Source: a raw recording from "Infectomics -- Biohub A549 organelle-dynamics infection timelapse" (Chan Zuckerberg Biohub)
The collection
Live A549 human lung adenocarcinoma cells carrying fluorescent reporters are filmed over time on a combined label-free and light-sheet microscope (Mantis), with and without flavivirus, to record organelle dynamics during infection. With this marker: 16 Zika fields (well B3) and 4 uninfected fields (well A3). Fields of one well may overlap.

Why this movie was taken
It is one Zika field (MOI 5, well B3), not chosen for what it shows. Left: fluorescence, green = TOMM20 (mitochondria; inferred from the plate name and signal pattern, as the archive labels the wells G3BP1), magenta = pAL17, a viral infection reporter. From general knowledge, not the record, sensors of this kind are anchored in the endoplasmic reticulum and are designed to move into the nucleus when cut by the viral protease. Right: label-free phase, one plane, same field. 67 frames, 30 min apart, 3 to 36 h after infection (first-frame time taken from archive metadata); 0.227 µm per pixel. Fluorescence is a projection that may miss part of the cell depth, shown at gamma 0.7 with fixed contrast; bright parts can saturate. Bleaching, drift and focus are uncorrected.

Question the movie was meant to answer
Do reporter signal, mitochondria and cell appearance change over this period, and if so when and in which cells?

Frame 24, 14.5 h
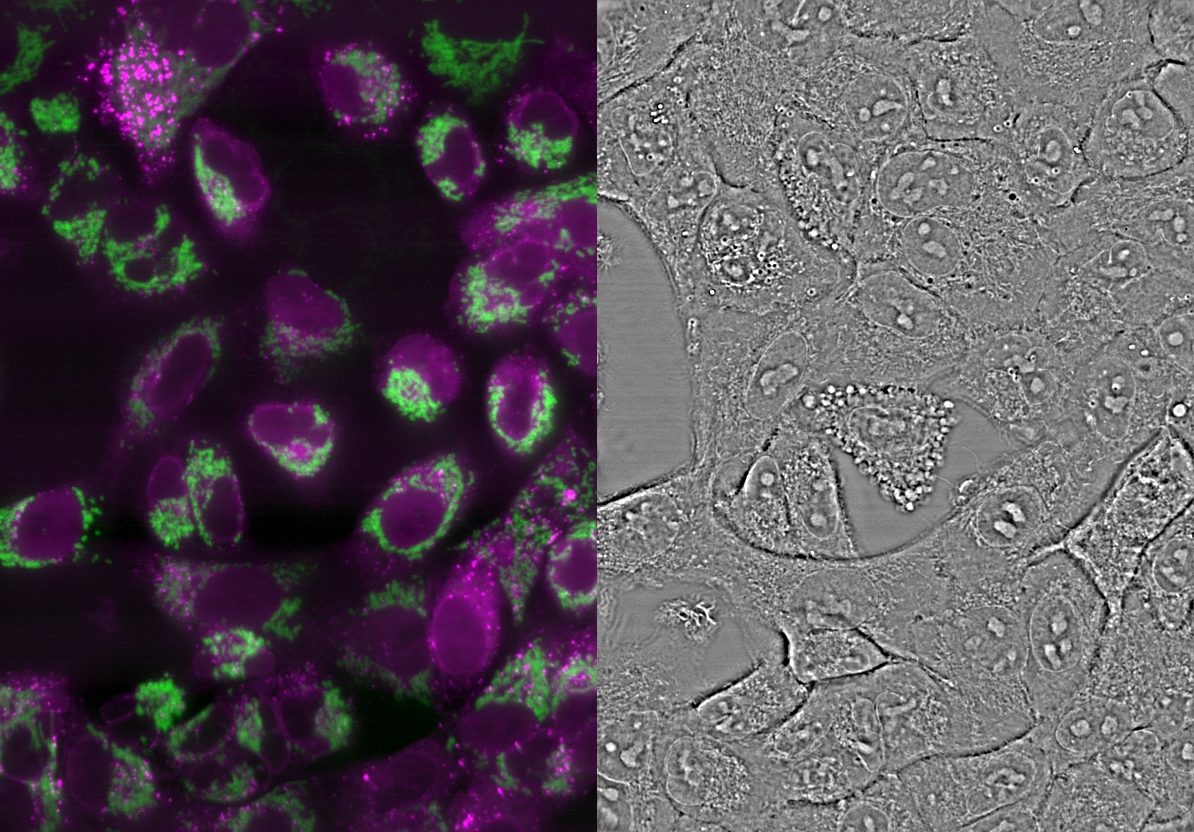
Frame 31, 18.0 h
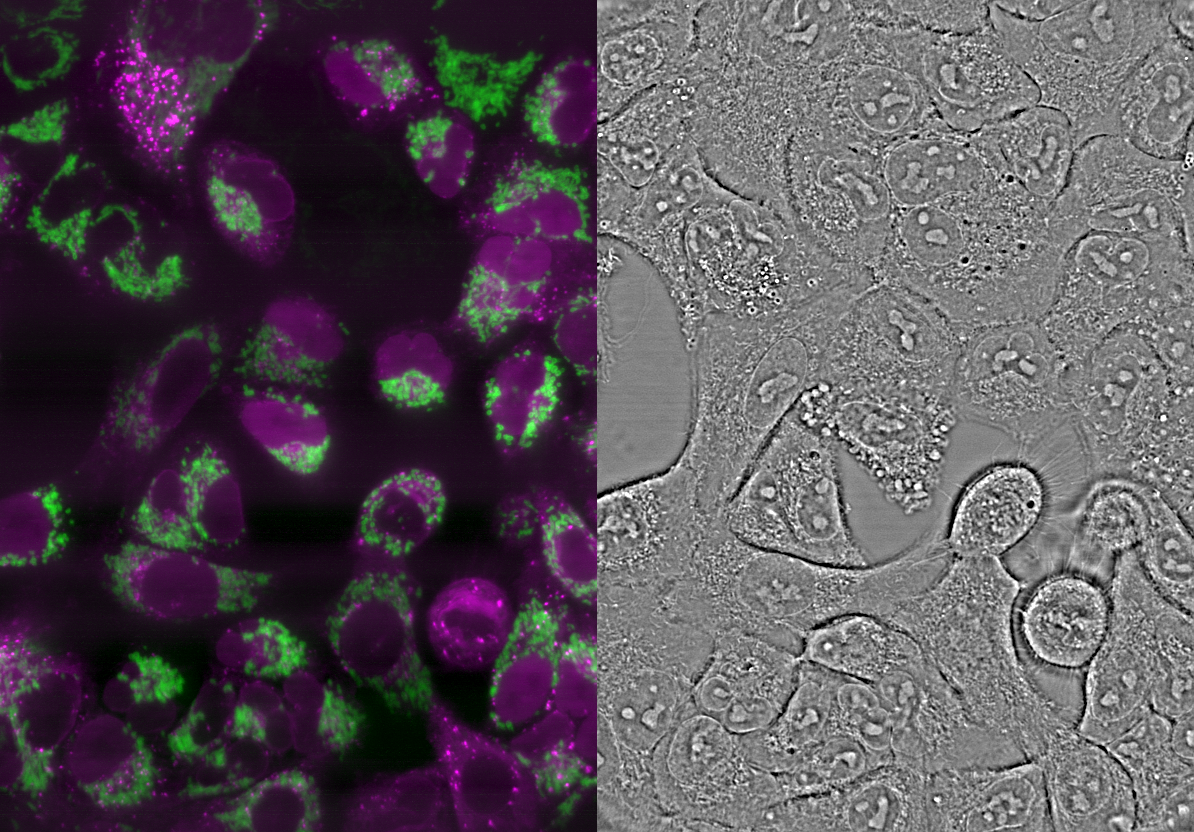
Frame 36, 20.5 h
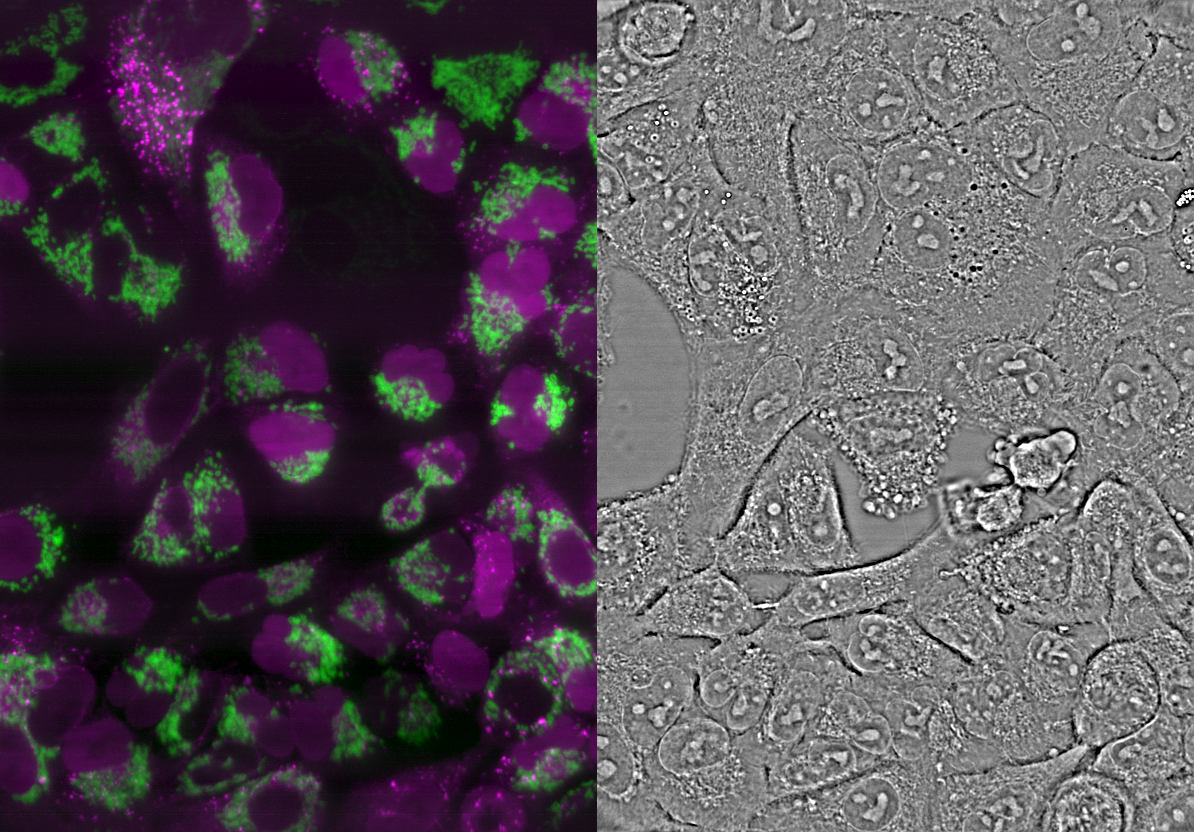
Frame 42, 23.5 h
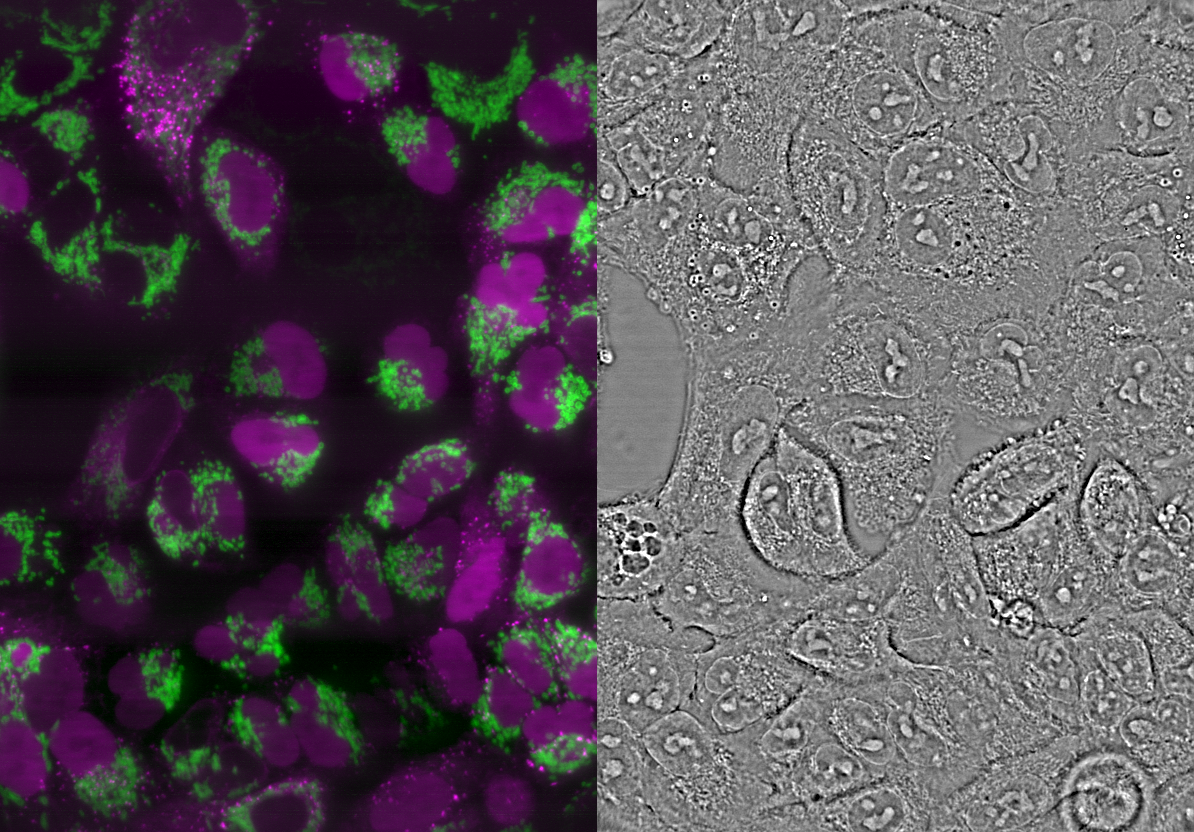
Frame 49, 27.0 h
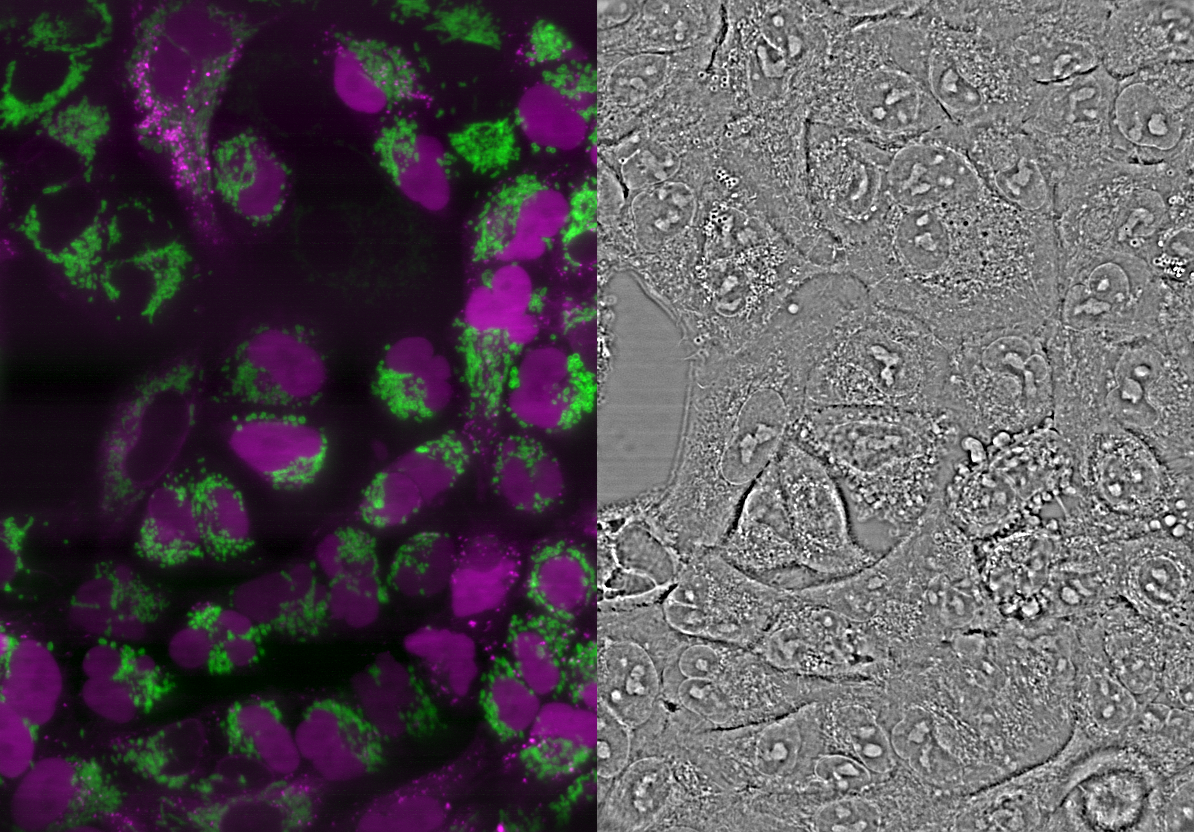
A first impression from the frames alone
Nuclei become petal-shaped around a mitochondria-rich pocket as they fill with pAL17. The frames show a right-hand nucleus already lobed by about 14.5 to 15 h with TOMM20 packed in its notch, and a lower-left nucleus that by 24.5 h has several lobes with large round mitochondria between them. Other filled nuclei follow. The deformation lasts many hours and does not require a division just before it. Inference: a perinuclear replication compartment or a reorganised cytoskeleton may press on the envelope, or the lamina may soften. Some A549 nuclei are irregular from the start.

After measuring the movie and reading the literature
Zika-infected cell nuclei more often notched and lobed
At 36 hours, 41 of 59 scored nuclei from a Zika-infected well were notched or lobed against 19 of 47 from an uninfected well, and in 5 of 9 infected cells followed back the notch or lobes were there before the infection reporter filled the nucleus; what bends them was not tested.

The requested test, nuclear solidity per cell aligned to reporter conversion, could not be obtained: automatic outlines failed on unfilled nuclei. Nothing here tests what bends the nuclei.

What is seen is this. Late in the movie many nuclei are cleft or petal-shaped with mitochondria in the notch, for hours. Scoring shuffled edge-only crops at 36 h, I called 41 of 59 Zika nuclei not smooth against 19 of 47 uninfected, and 18 of 59 against 2 of 47 multi-lobed. That is an excess in two fields of one Zika well over two fields of one uninfected well, by one incompletely blind scorer on nuclei I picked.

Several results cut against a simple viral effect. At the earlier time there was no excess: 9 of 31 Zika against 14 of 32 uninfected nuclei not smooth. But 25 of 56 early Zika crops were unscorable, against 2 of 61 late, and three of five nuclei followed in the main movie were among the early unscorable ones. The apparent rise with time is therefore not trusted. Counting unscorable nuclei as lobed shrinks the late multi-lobed gap to 33% against 20%. Lobe score did not follow reporter brightness. An uninfected field holds a rosette nucleus with mitochondria between its lobes.

The timing in the first reading is mostly not supported. Of nine Zika nuclei followed back, five were notched or lobed before clear filling, one became bilobed while filling, two had only shallow notches beforehand and one never formed petals. Seven of the nine came from divisions at 4.5-8.5 h, one of these probable. The first reader's remark that no recent division is needed is thus doubtful for these cells. Of two uninfected divisions followed, one gave smooth daughters and one a transiently folded nucleus; rates were not counted.

The projection may omit depth. It could make one folded nucleus look like separate lobes, or mitochondria above a nucleus look notched into it. Both wells share the display, so it should not alone create the late difference, but filling sharpens outlines and infected cells may differ in height.

The best explanation, at about even odds, is known biology: PMC8699624 states that ZIKV-infected nuclei are typically bean-shaped beside the viroplasm, and in A549 replication vesicles cluster on one side of the nucleus (PMC13288479). That this compartment fills the pocket here is inference. What is left as new is modest: several lobes rather than one bend, and lobing before reporter fill in 5 of 9 followed cells. Deciding needs the archive's virtual-stain nuclei, cells grouped by time since division, more wells, and markers for ER and viral RNA.

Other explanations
1. Visibility, about 25% as main cause and certainly contributing: filled nuclei show clefts that dim unfilled ones hide. For: 25 of 56 early Zika crops unscorable, 2 of 61 late. Against: 47 of 56 late uninfected crops were scorable, yet only 2 multi-lobed.
2. Irregular nuclear reassembly after division, virus-independent, about 15%. For: 7 of 9 followed Zika nuclei came from divisions at 4.5-8.5 h (one probable). Against: of 2 uninfected divisions followed, one gave smooth daughters; the other had a folded nucleus at 15 h that later looked smoother, with later identity uncertain. Division-aligned rates in both wells were not counted.
3. Light or culture stress, or a well difference, about 10%: one well per condition, not excludable.
4. Lamina softening or envelope damage by viral protease: untested.
5. Early apoptosis, low: nuclei stay lobed more than 15 h in persisting cells.

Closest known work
Nearest: PMC8699624 (opened in part). In ZIKV-infected SNB19 cells a mature viroplasm forms in 79% at 24 h (23% at 12 h), and 'the nucleus is typically distorted into a concave bean-like shape adjacent to the viroplasm'; it cites Figure 1 and Movie S1. Same: a one-sided juxtanuclear pocket and an indented nucleus. Differs, and what is left as new: A549, several lobes rather than one bend, order relative to a protease reporter; none shown to be caused by virus here.
PMC13288479 (opened in part): ZIKV and WNV replication vesicles cluster on one side of the nucleus in A549, as an aggresome; nuclear shape not found in passages read.
PMC13517270 (opened in part): toroidal ZIKV compartment, an NS3-driven equivalent; nuclear shape not found in passages.
PMC10766649 (opened in part): SUN2 and cytoskeleton in flavivirus replication; shape not found.
PMC12968617 (opened in part): vimentin compacts near the nucleus with DENV; shape not found.
PMC9640912 (not opened): live DENV reporter of ER expansion.

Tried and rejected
Seeded watershed followed many filled nuclei but leaked in unfilled ones; a polar-path outline under-filled nearly all. Neither set of solidity values is used. A first decoding failed on a score list of the wrong length; scores were re-entered by crop number before decoding. My first version of this report gave late Zika unscorable crops as 12 of 59; the result is 2 of 61. The third uninfected field was viewed, not scored.

